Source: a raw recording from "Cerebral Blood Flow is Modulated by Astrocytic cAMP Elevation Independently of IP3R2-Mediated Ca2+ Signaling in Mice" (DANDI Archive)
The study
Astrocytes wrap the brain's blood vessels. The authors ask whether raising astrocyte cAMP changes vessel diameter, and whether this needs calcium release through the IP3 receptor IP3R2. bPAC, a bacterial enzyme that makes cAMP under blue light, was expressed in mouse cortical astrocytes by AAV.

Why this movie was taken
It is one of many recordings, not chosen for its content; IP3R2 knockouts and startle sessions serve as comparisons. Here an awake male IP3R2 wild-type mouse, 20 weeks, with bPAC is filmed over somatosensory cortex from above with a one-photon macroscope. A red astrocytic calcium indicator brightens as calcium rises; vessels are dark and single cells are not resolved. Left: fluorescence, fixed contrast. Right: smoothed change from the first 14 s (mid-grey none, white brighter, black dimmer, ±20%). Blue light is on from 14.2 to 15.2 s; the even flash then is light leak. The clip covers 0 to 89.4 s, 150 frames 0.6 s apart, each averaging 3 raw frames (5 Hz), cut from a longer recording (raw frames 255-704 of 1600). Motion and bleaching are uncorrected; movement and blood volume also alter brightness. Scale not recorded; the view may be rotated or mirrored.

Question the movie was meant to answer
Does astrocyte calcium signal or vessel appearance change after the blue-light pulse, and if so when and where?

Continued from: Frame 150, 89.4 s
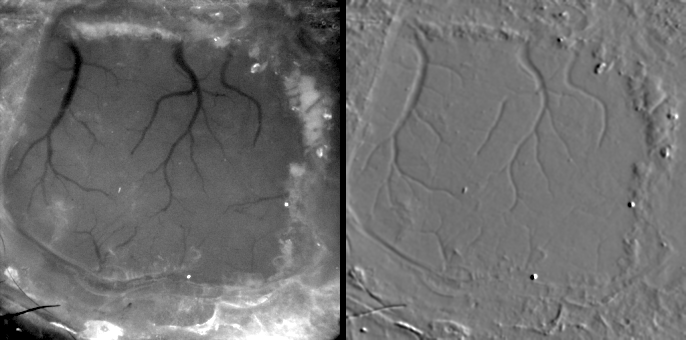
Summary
Astrocytes sheathe cortical vessels, and their pooled indicator glow reports calcium across this window. Blue light should make bPAC produce cAMP inside them, though no cAMP is measured. Before the pulse, brightness stayed within about 1.5% of baseline, with small vessel-trace fluctuations at 9.6 and 13.8 s. Light leak hid the tissue from 14.4 to 15.0 s. At 15.6 s the cortex was about 5% brighter, most strongly around the finer branches near the curved margin. The glow peaked near 7.6% at 16.8 to 17.4 s, kept about 60% of that at 19.8 s, halved by about 21 to 22.5 s and left under 2% at 27.6 s. It built in place, without a travelling wave, which would suit many astrocytes releasing calcium together and then clearing it. A weaker glow at 30 to 31 s on the same ground may be a small further rise; the brightening at 39 to 41 s was shared by the whole view. The trunks were slightly darker than nearby cortex from 15.6 to about 25.8 s, without widening. The mouse shifted slightly around 39 s and from about 64 s, then jumped at 70.8 s and mostly stayed displaced, with no calcium surge visible.

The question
The movie answers this partly. The astrocyte signal does rise after the pulse, over a broad area of cortex: about 5% at 15.6 s, a peak two seconds after light-off, then a fall over roughly 12 s. Whether it is all calcium is uncertain. The jump at 15.6 s is as large in an IP3R2-knockout mouse of this dataset, which peaks near 6% and fades to a similar fraction by 19.8 s, so it need not involve IP3R2 and may include a blue-light effect on the indicator. The further growth to 16.8 s is larger here, about 3% against about 1% in the knockout, and argues better for calcium, though arousal is not excluded. Vessel width stayed within about 2% in the 20 s after the pulse. The trunks nevertheless darkened by roughly 0.2 to 1.1% against the cortex for about ten seconds, longer than any swing before it; extra blood too slight to widen them is possible, as is unequal glow. No vessel change lasts, and the edges at 89.4 s are displacement.

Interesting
1. The first glow is uneven, and the weak glow at 30.6 s favours the same ground. Astrocytes there may carry more bPAC or indicator, receive more light, or respond more readily. The pattern is clear, its cause unknown. Mapping expression and moving the light spot would separate these.

2. The glow has an immediate part and a part that grows in darkness. The first may be the indicator reacting to blue light, as R-GECO1 does without calcium (PMC3586699), and the second calcium release. Confidence is low, from one recording and few comparisons. Light in mice with indicator but no bPAC, a cAMP sensor and more knockouts would test this.

3. The vessels darken against the cortex after the pulse, hardly deepen as the glow grows, and behave similarly in another recording of this mouse. Blood volume may have risen, through cAMP or through light alone, which dilates arterioles in mice without light-sensitive proteins (PMC5290324). Confidence is low, because width did not change and two other mice differ. Diameter measured at higher magnification, with and without bPAC, would help.

